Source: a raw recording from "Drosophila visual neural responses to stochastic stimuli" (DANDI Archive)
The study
The authors alter ion channel expression in single cell types of the fly motion-detection circuit, to ask how the timing of excitatory and inhibitory inputs relates to the speed tuning of the direction-selective T4 and T5 cells. Mi1 is an excitatory medulla input to T4.

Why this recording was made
It is one of many from different flies, controls and manipulated, collected to measure visual responses of identified cell types; it was not chosen for what it shows. A living female Drosophila expressing a dominant-negative eag potassium channel in Mi1 is imaged in the optic lobe. Single grey panel: GCaMP6f in Mi1, brighter when calcium rises (930 nm excitation). No label names individual structures. The clip has 195 frames, about 0.31 s apart, 0 to 59.69 s, each the average of 4 raw frames (4109-4888 of 10105), so fast changes are blurred. Times assume 13 Hz; a series header says 3 Hz, taken to be an error. Visual stimuli were used in the session, but what was shown during this clip and when is not stored. Frames seem already motion-corrected; no bleaching correction; light smoothing; fixed contrast, gamma 0.9; scale not recorded. Stripes or uniform flicker are probably stray stimulus light.

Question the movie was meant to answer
Does GCaMP6f fluorescence in these Mi1 neurons change during the clip and, if so, where and with what time course?

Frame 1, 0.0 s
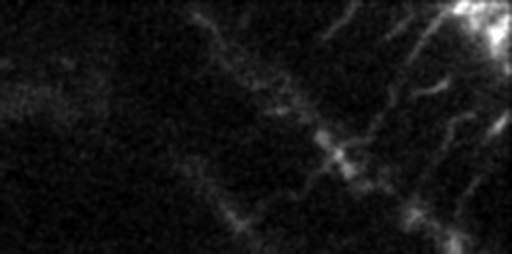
Mi1 neurons carry the ON (brightness-increase) signal through the medulla, one per visual column. In other studies, light dims the output of L1, whose glutamate inhibits its targets through GluClα. Mi1 is released and depolarizes, calcium enters, and its cholinergic terminals excite T4 dendrites. L1 is not the only control: Mi1 keeps its light responses when GluClα is removed from Mi1 alone, and GABA acting through Rdl also shapes ON responses (PMC6845231). Each cell has a soma in the cortex and a neurite that arborizes mainly in layers M1, M5 and M9-10, the last supplying T4. Here a dominant-negative Eag should weaken a voltage-gated potassium current that helps repolarize Mi1, so its depolarizations may be larger or longer. That could alter the timing of T4's excitation and thus its speed tuning, although this clip, without a control, cannot show the difference.

At the start, Mi1 arbors form two roughly parallel bands, probably two medulla layers, and thin neurites cross between them as columnar fibres would. One neurite runs from a very bright cluster at the tissue edge, perhaps somata or a denser arbor, to a knotted stretch of the nearer band, and a fainter one continues to the second. Fluorescence is low in most neurites and higher in the knots, but one frame cannot separate calcium from indicator amount or neurite thickness. This is the baseline against which any calcium change must be judged.

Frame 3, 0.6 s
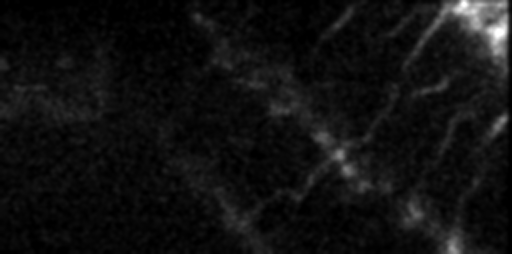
Mi1 dims slightly in these first 0.6 s, and the drop is already shared by several columns. Both arbor bands and the central knot lose roughly 15 to 20% of their starting fluorescence, and the short isolated neurite and the bent fibre near the tissue edge lose about a quarter. That could be the start of a calcium fall, but frame-to-frame scatter is about 10%, so three frames cannot settle it.

The neurites do not all follow: the stretch between the two bands stands out more at 0.6 s, while the link where the long neurite joins the knots fades. Such opposite changes along fibres probably reflect small shifts of the living brain through the focal plane, which in-plane motion correction cannot undo.

The neurites still count as possible sites of calcium change. In another recording from this fly, light flashes change GCaMP6f fluorescence strongly in the connecting neurites as well as in the arbors, as expected if depolarization spreads through such short, compact processes. A calcium signal should therefore be sought as a change shared by arbors and neurites in many columns and lasting several frames.

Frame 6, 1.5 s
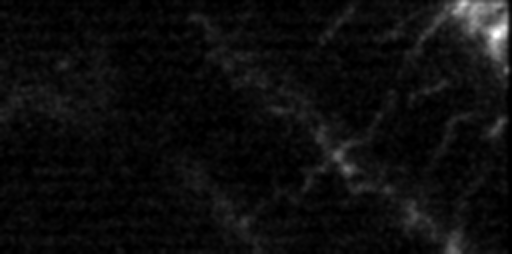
Mi1 fluorescence falls across every visible column, the first sustained change and probably the start of a real fall in calcium. By 1.5 s both arbor bands and the central knot have lost about a third of their 0.0 s signal. The long neurite and the short isolated neurite have dimmed by more.

Faint horizontal stripes appear at about 1.2 s as the dimming proceeds. If they are stray stimulus light, the visual scene has just changed and Mi1 may be responding with a decrease. In other studies, Mi1 calcium drops below rest when L1 depolarizes and Mi1 hyperpolarizes (PMC6079023), and GABAergic feedback from C2 also suppresses Mi1 (PMC13211874). Either could act here, but the stripes do not show what the fly saw. The stripes add no measurable light to the tissue-free background, so they do not by themselves make Mi1 look dimmer.

Single fibres still flicker: the long neurite breaks into pieces and the bent fibre weakens at 1.2 s. Small movements in depth probably add to the fibre changes. Whether the whole population stays dim will help separate calcium from movement.

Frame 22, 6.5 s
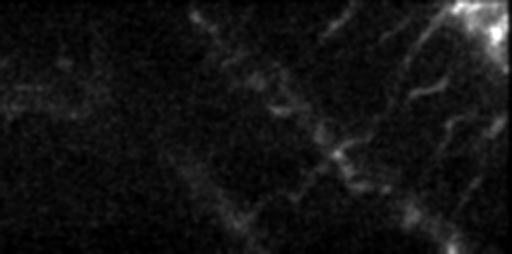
Mi1 stays dim for about four seconds and then recovers, and the low period matches the stripes. From 1.5 to 5.5 s, while stripes are present, both arbor bands, the central knot and most neurites sit well below their starting level, with arbors reaching about 0.8 of their clip average. The stripes are gone by 5.8 s. Between 5.8 and 6.5 s arbors and neurites brighten together: the central knot and second band gain by nearly half, and the short isolated neurite roughly doubles.

A sustained fall in Mi1 calcium during one visual stimulus, followed by release when it ended, would produce this. Stray light could not, since it would add haze, and the dark background stays level. Mi1 is known for calcium rises to brightening, so a fall that lasts the whole stimulus suggests net inhibition, perhaps a darker or suppressive pattern on these columns, though the stimulus is unknown.

Depth also varies: the fragment at the tissue edge is brighter from 2.5 to 4.9 s and blurrier at 6.5 s while its neighbours sharpen. That is local and short-lived, unlike the shared low state. One episode cannot prove that the stimulus caused it.

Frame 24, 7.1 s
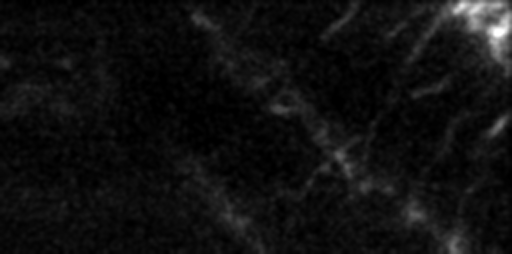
Mi1 keeps most of its arbor recovery, so the rise after the stripes stopped was not a brief flicker. At 7.1 s the far and outlying parts of the nearer band remain well above their level during the stripes, and the second band is slightly brighter than at 6.5 s. Only the central knot and several neurites slip back, the short isolated neurite most. A calcium level restored across the arbors, with extra flicker in single fibres, fits this best.

Movement in depth accounts for the fibre changes. The edge fragment brightens and sharpens as the short neurite and bent fibre dim, the long neurite's link to the knots fades, and a faint thin process appears beside it, heading past the junction. Mi1 could not grow or reroute processes this fast; the focal plane has probably reached neighbouring segments at a slightly different depth.

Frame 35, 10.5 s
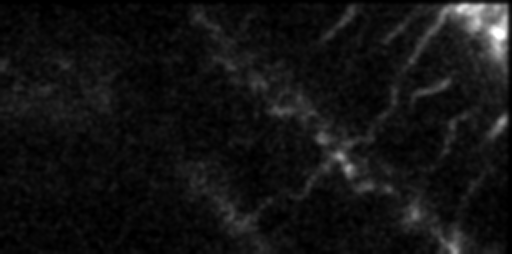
Mi1 brightens gradually over these three seconds and reaches a crest near 10.5 s, a shared rise in both arbor bands. Arbor fluorescence climbs to about 1.3 times its clip average, some 60% above its low point near 5.5 s, with no stripes present. The central knot rises most from its 7.1 s level, and the short isolated neurite and the lower long neurite brighten with it. This looks like Mi1 calcium still climbing after the suppressive episode ended, over seconds rather than the fraction of a second that GCaMP6f needs. A slow return of Mi1's resting calcium, or a gradual loss of inhibition, could set that pace.

The neurites brighten with the arbors, as they do during flashes in another recording from this fly, so their gain does not argue against calcium. Refocusing still adds to it: the long neurite is broken at 7.1 s and well traced at 10.5 s, and intermittent blank margins indicate that motion correction was offsetting real tissue displacement.

With the path visible from the edge cluster through both bands, one columnar Mi1 probably links them, although overlapping fibres remain possible.

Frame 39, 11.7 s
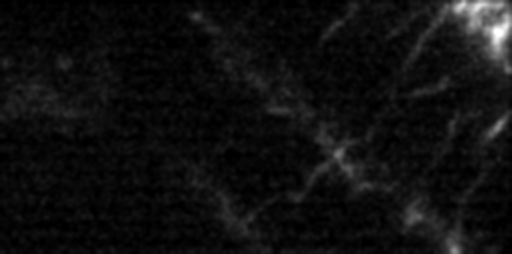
Mi1 dims again across columns as stripes return, repeating the change seen near 1.2 s. From 10.5 to 11.7 s both arbor bands and the central knot lose about a quarter to a third of their signal. Stripes are clear from 11.1 s. A second shared loss at stripe onset makes a visually driven fall in Mi1 calcium more likely than before, and the round interval of about ten seconds suggests a programmed stimulus.

The neurites dim unevenly. The long and short neurites fall sharply, while the neurite between the bands and the fragment at the tissue edge nearly hold. A loop in the nearer band is clearest around 11.1 to 11.4 s and reduced to a short bar by 11.7 s. Small depth changes over a few hundred milliseconds probably add these differences to the common decline.

The route into the knots looks less certain than at 10.5 s. At 10.8 s the short isolated neurite seems to run into the lower part of the long neurite. It may be a branch, or another column's fibre crossing at a different depth, so a single Mi1 linking both bands remains only a possibility.

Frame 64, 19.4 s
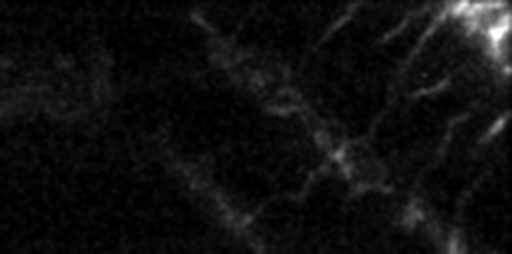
Mi1 goes through a second low state and a second recovery. Both arbor bands bottom at about 0.8 of their clip average between 12.6 and 13.5 s, partly recover around 14.2 s, and stay mostly low until about 16 s. The stripes run from 11.1 s to about 16 s. Once they stop, arbors and neurites brighten together between 16.3 and 17.5 s and hold a crest of about 1.15 through 19.4 s, a gain of about 40% from the low point. The central knot joins, though it gains less than the outer stretches.

Two falls with stripes and two recoveries after them point to a stimulus that lowers Mi1 calcium while it lasts. The repeat also argues against bleaching and against chance drift in depth, neither of which should reverse on a five-second schedule. The small loop still alternates between ring and bar, so faster depth changes continue on top of the slow cycle.

At 15.4 s the short isolated neurite appears to continue faintly toward the edge cluster. This favours a separate columnar fibre over a branch of the long neurite.

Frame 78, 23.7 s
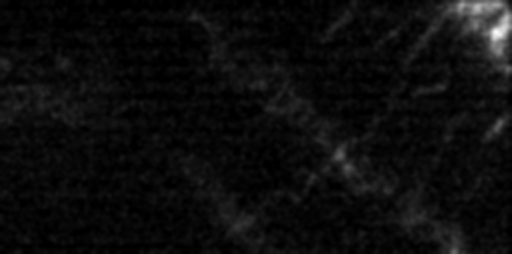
Mi1 loses its signal again as stripes return, the third fall of this kind. Arbors hold their crest until about 20.3 s, stripes appear at 20.9 s, and by 23.7 s both bands and the central knot have lost about a third of their fluorescence. The neurites fall together with the arbors and by more: the upper long neurite and the short isolated neurite lose about half. There is no clear lead of arbors over cable.

The fall takes two to three seconds, too slow for indicator kinetics alone, so Mi1 calcium probably declines gradually while the stimulus is on. Net inhibition building during the stimulus would do this, through L1, C2 feedback or a wider surround; these frames cannot say which.

Focus still varies within this trend: the long neurite runs cleanly into the central knot at 20.0 s, then fragments, and at 22.2 s the short isolated neurite nearly meets it. That weakens my 19.4 s preference for a separate columnar fibre; a branch remains possible.

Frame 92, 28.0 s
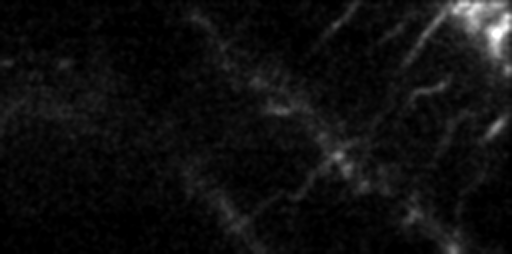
Mi1 recovers across columns for the third time, again just after the stripes end. Stripes weaken by about 25.8 s and are gone at 26.2 s. By 27.1 s both arbor bands and the central knot stand about half above their 23.7 s level, and most of that gain is kept at 28.0 s. The upper long neurite more than doubles. The central knot clearly takes part, so this is a recovery of the arbors as well as the cable and fits a return of Mi1 calcium once the stimulus ends.

Uneven fibre changes ride on it. The upper long neurite is strong at 26.5 s, weaker at 27.4 s and strong again at 28.0 s, and the small loop opens into a ring at 27.4 s and becomes a bar by 28.0 s. Small depth changes explain that flicker, but not a rise shared by all arbors.

At 25.8 s the short isolated neurite runs almost unbroken into the central knot while the upper long neurite is faint; at 27.4 s the long neurite is the better-traced route. This further weakens my 19.4 s view of a separate fibre: the two probably converge just before the knot, as branches or as closely apposed fibres.

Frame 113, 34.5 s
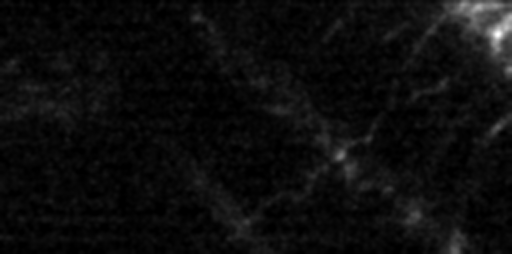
Mi1 reaches its strongest crest since the start and then dims with the next stripes. From 28.6 to 30.8 s both arbor bands and the central knot stand at about 1.25 times their clip average, with the knot close to its 0.0 s brightness. Signal starts to slip from 30.8 s, stripes become clear at 32.0 s, and by 34.5 s arbors are at about 0.77, a fall of nearly 40%. The short neurite and other thin fibres follow the same course, as they do when flashes change Mi1 calcium in another recording from this fly.

This is the fourth shared fall accompanied by stripes, at intervals near ten seconds, so a stimulus-locked decrease in Mi1 calcium is now the best reading. The return almost to the starting level before it shows that bleaching contributes little. A crest this high also shows that Mi1 can rebound fully from each low period.

At 28.9 and 34.5 s, the link climbs toward the long neurite, passing the short one without visibly joining it. This supports the long neurite as the main route into the knot, and makes the convergence I favoured at 28.0 s less certain.

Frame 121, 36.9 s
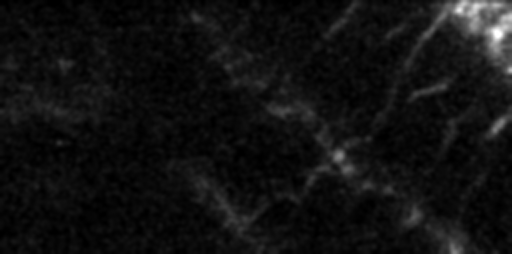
Mi1 recovers within a frame of the stripes ending, the sharpest recovery so far. At 35.7 s stripes are strong and arbors low. At 36.0 s the stripes are gone and both arbor bands, the central knot, the neurite between the bands and the short isolated neurite have all brightened by roughly a quarter or more. Signal dips at 36.3 s in the knot and both bands, then builds to a higher level by 36.9 s, with the knot about a quarter above its 35.7 s value.

A shared rise this tightly tied to the end of a stimulus is what release from inhibition would produce, and GCaMP6f can rise that quickly. The dip may be movement, since the thin fibres shift unevenly in the same frames. If stripes are stimulus light, Mi1 is lower during them and higher after, which is not a simple response to light coming on; the stimulus itself is unknown.

At 35.7 s the short neurite again seems to lead toward the knot, but at 36.9 s the long neurite runs nearly continuously past it. This favours the long neurite as the main route, with the short one probably crossing close by, though a branch remains possible.

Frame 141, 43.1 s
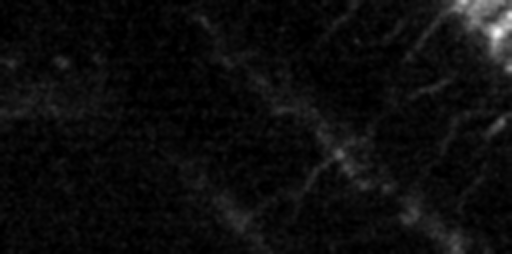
Mi1 holds a crest for about four seconds and dims again when stripes return. From 37.2 to 40.9 s arbors average about 1.14 of their clip level, and the central knot comes within about 5% of its 0.0 s brightness at 38.8 s. Stripes appear abruptly at 40.9 s, when Mi1 is still bright. The fall follows: by 43.1 s both arbor bands have dropped by about a quarter to a third, and the central knot and short isolated neurite by close to half.

The order is useful. Stripes lead and fluorescence declines over the next two seconds, as expected if the stimulus suppresses Mi1 and calcium then drains. Inhibitory feedback or surround inhibition are candidates, but the stimulus is unknown.

Some fibre changes are still movement. At 43.1 s the neurite leaving the knot shows a faint straight extension instead of its clear bend toward the second band. Mi1 would not reroute this fast.

From 39.1 to 40.9 s the long neurite is traceable into the knot, with the short one ending beside it, which further favours the long neurite as the main route.

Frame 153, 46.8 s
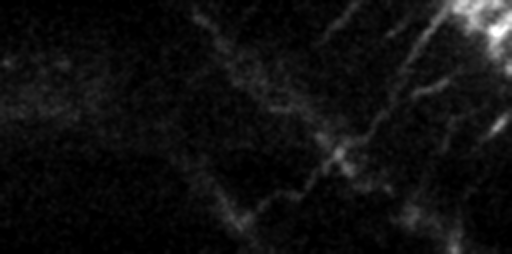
Mi1 stays low until the stripes end and then recovers in both arbors and cable. Stripes last to about 45.8 s and are gone at 46.2 s. Between 45.8 and 46.8 s the central knot rises by about 40%, the far stretch of the nearer band by about two thirds and the second band by about half. The upper long neurite and short isolated neurite gain still more. The outlying knots of the nearer band gain less at first. A calcium rise shared by Mi1 columns after the stimulus stops explains this, with refocusing probably adding to the neurites.

This is the fifth such recovery, again about ten seconds after the last. A stimulus alternating five seconds on and five seconds off would set that rhythm.

At 46.8 s one nearly unbroken path runs from the edge cluster through the central knot to the second band. This strengthens the case for a single columnar Mi1 linking both layers, with the short neurite ending beside it; overlapping fibres remain possible.

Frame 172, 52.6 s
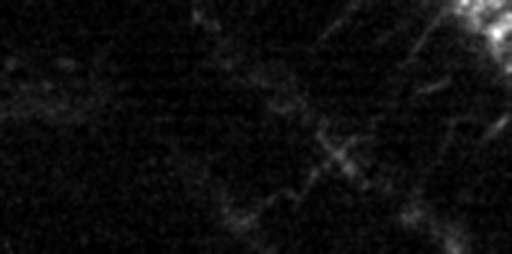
Mi1 holds a crest from 46.8 to about 51.1 s and then falls with the next stripes. Arbors average about 1.13 of their clip level through the crest, peaking near 49 s. Stripes are uncertain until about 51.4 s and strong at 52.0 s. By 52.6 s both arbor bands and the central knot have lost about a third of their crest signal, and the short isolated neurite and edge fragment fade as well.

The cycle has now repeated with little change, so a periodic stimulus that lowers Mi1 calcium is well supported. Stray light shifting the recorded baseline is not a good alternative, because the tissue-free background does not move with the stripes and the diffuse patch beyond the second band does not dim with Mi1.

Depth changes continue before the dimming: the long neurite kinks and breaks from 48.6 s while the arbors stay fairly steady. The neurite between the bands remains traceable at 52.6 s although its link toward the edge cluster is lost, so the single-Mi1 path is not further supported here.

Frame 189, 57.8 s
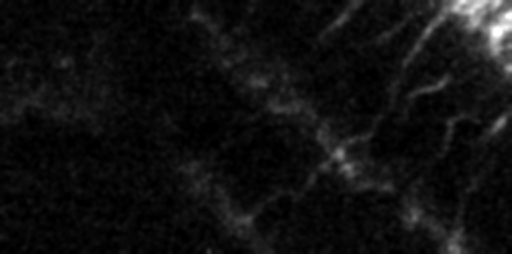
Mi1 stays dim while the stripes last and recovers within about half a second of their end. Stripes persist to 55.7 s and are gone at 56.0 s. Signal begins to return at 56.3 s, and by 56.6 s both arbor bands, the central knot, the upper long neurite and the short isolated neurite are all clearly brighter. At 57.8 s arbors stand at about 1.2 of their clip average, more than 40% above the low state, with the thin fibres higher still.

Arbors and neurites recover together, as expected if calcium changes throughout compact Mi1 cells. The steady ten-second rhythm, and the fact that the low level is almost the same each time, fit repeated suppression by the same stimulus. Movement locked to the stimulus is the main alternative, but over the cycles so far the fibres keep their width and position as they dim, which a shift out of focus would not do.

At 57.8 s the path from edge cluster through knot to second band is again nearly continuous, with the short neurite ending beside it, supporting a single columnar Mi1.

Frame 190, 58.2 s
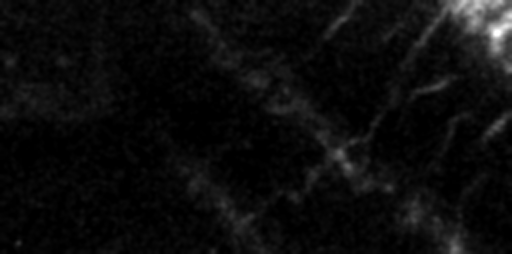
Mi1 shows no biological response in this 0.3 s step, although every arbor looks dimmer. The central knot, both bands and most thin fibres drop by about 20 to 35% in a single frame. The tissue-free background and the diffuse patch beyond the second band drop too, which calcium in Mi1 could not cause. No stripes are present, so this is not the stimulus-linked fall seen before, and it does not mark the end of the recovery.

Some fibre changes are local, as expected if the tissue is also shifting in depth. The long neurite weakens and kinks along its upper part, and the edge fragment becomes longer and less compact.

The short neurite's inner end turns down beside the long neurite without clearly joining it. It may continue alongside rather than end there, as I wrote at 57.8 s, though the trace is too faint to settle this.

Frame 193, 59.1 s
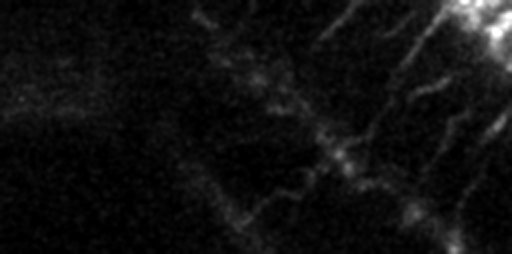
Mi1 returns to its recovered level, so the single-frame drop at 58.2 s was not a calcium fall. By 58.8 s both arbor bands and the central knot are about a fifth brighter and remain near that level at 59.1 s. With no stripes present, this is the plateau expected between stimuli rather than a new response.

The thin fibres change more than the arbors: by 59.1 s the upper long neurite and the short neurite are well above their 58.2 s level. Part of this is probably refocusing, since the fibres also sharpen.

The better focus shows more of the columnar layout. The bent fibre now extends almost to a knot of the nearer band, and a fainter neighbour descends to another, roughly parallel to the long neurite. This fits separate Mi1 cells serving neighbouring columns, though neither fibre can be followed to a soma. The short neurite's inner end again turns down beside the long neurite without joining it, so its continuation remains unresolved.

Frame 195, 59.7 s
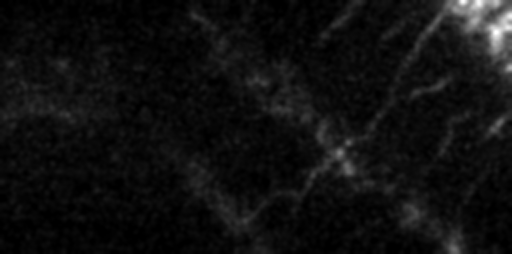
Mi1 ends the clip in the recovered state, without stripes and without a further response. Over these 0.6 s the outlying knots of the nearer band lose some signal, and the short neurite and edge fragment dim, within the usual flicker. The long neurite runs smoothly into the central knot at 59.7 s, and the neurite between the bands leaves the knot as one unbroken process.

The path from edge cluster through knot to second band is now among the clearest seen, which supports a single columnar Mi1, though overlap is not excluded. The short neurite still does not visibly join it.

Over the minute, Mi1 dimmed by about 30% in its arbors six times, each time with stripes lasting about five seconds, and recovered each time they stopped. The dimming reached arbors and neurites alike without blurring or displacing them and spared the diffuse patch, so a stimulus-locked fall in Mi1 calcium is the likeliest cause. A calcium-insensitive signal would be needed to prove it. The clip cannot link it to the weakened Eag current, since a control fly in the same dataset also dims with stripes, though less.

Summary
Mi1 neurons carry brightness-increase signals through the medulla to T4. In other studies, light relieves L1's glutamatergic inhibition and Mi1 calcium rises, while parallel GABAergic inhibition also shapes the response (PMC6845231, PMC13211874). Here dominant-negative Eag may prolong Mi1 depolarization, but this clip has no control to show it.

Thin neurites cross two arbor bands, probably medulla layers. Mi1 fluorescence follows a regular cycle of about ten seconds. Stripes, probably stimulus light, are present at about 1.2–5.5, 11–16, 21–26, 32–36, 41–46 and 52–56 s. In each epoch both bands, the central knot and the neurites dim, and they recover when the stripes stop. Arbors fall by about 30%, neurites by about 40%. The low level is nearly the same each time, so bleaching is minor; the crests decline somewhat.

The dimming is not a loss of focus. Averaged over the cycles, fibres keep their width and position, no Mi1 structure brightens, and the background and a diffuse patch beyond the second band stay level. Faster flicker, with fibres breaking and rejoining within a second, is probably movement in depth.

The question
Yes, with one reservation. Mi1 GCaMP6f fluorescence changes in both arbor bands, the central knot, the edge cluster and the thin neurites, together. It falls over about two seconds after stripes begin, stays low until they end, starts to rise within about 0.3–0.6 s (sharpest at 35.7–36.0 s), and then climbs for two to five seconds. A fall in Mi1 calcium during the stimulus, and its release afterwards, is the likeliest cause. In another recording from this fly, flashes change neurites as well as arbors, so the neurite changes here do not argue against calcium.

The reservation is that no calcium-insensitive signal was recorded. Neurites fall more than arbors here but less in the flash recording, so some stimulus-locked movement may contribute. What was shown is not stored, so neither the stimulus nor a true latency can be assigned, and four-frame averaging would blur fast transients.

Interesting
1. An ON cell is dimmer while a probable stimulus is present. The stripes do not raise the mean background, so the stimulus may be a changing pattern around a steady mean that recruits net inhibition, for instance from C2 or the surround. This is a guess. Another fly with the same manipulation shows the cycle more strongly, and a control fly shows it more weakly; two flies cannot show an Eag effect. Stimulus records, a calcium-insensitive red marker, and matched controls would test it.

2. One path often runs from the edge cluster through the central knot to the second band (46.8, 57.8, 59.7 s) and is continuous in the time-averaged image, suggesting a single columnar Mi1. I am moderately confident, but the short neurite beside it could be a branch or a neighbour. Single-cell labelling with a depth stack would decide.

3. The diffuse patch beyond the second band does not share the cycle, and its left and right parts are mirror images of each other. That symmetry suggests the scanner retraced the same tissue at its turning point, so the patch's shape should not be read as a medulla layer. What the tissue is remains unknown. A neuropil counterstain and a shifted field of view would identify it.

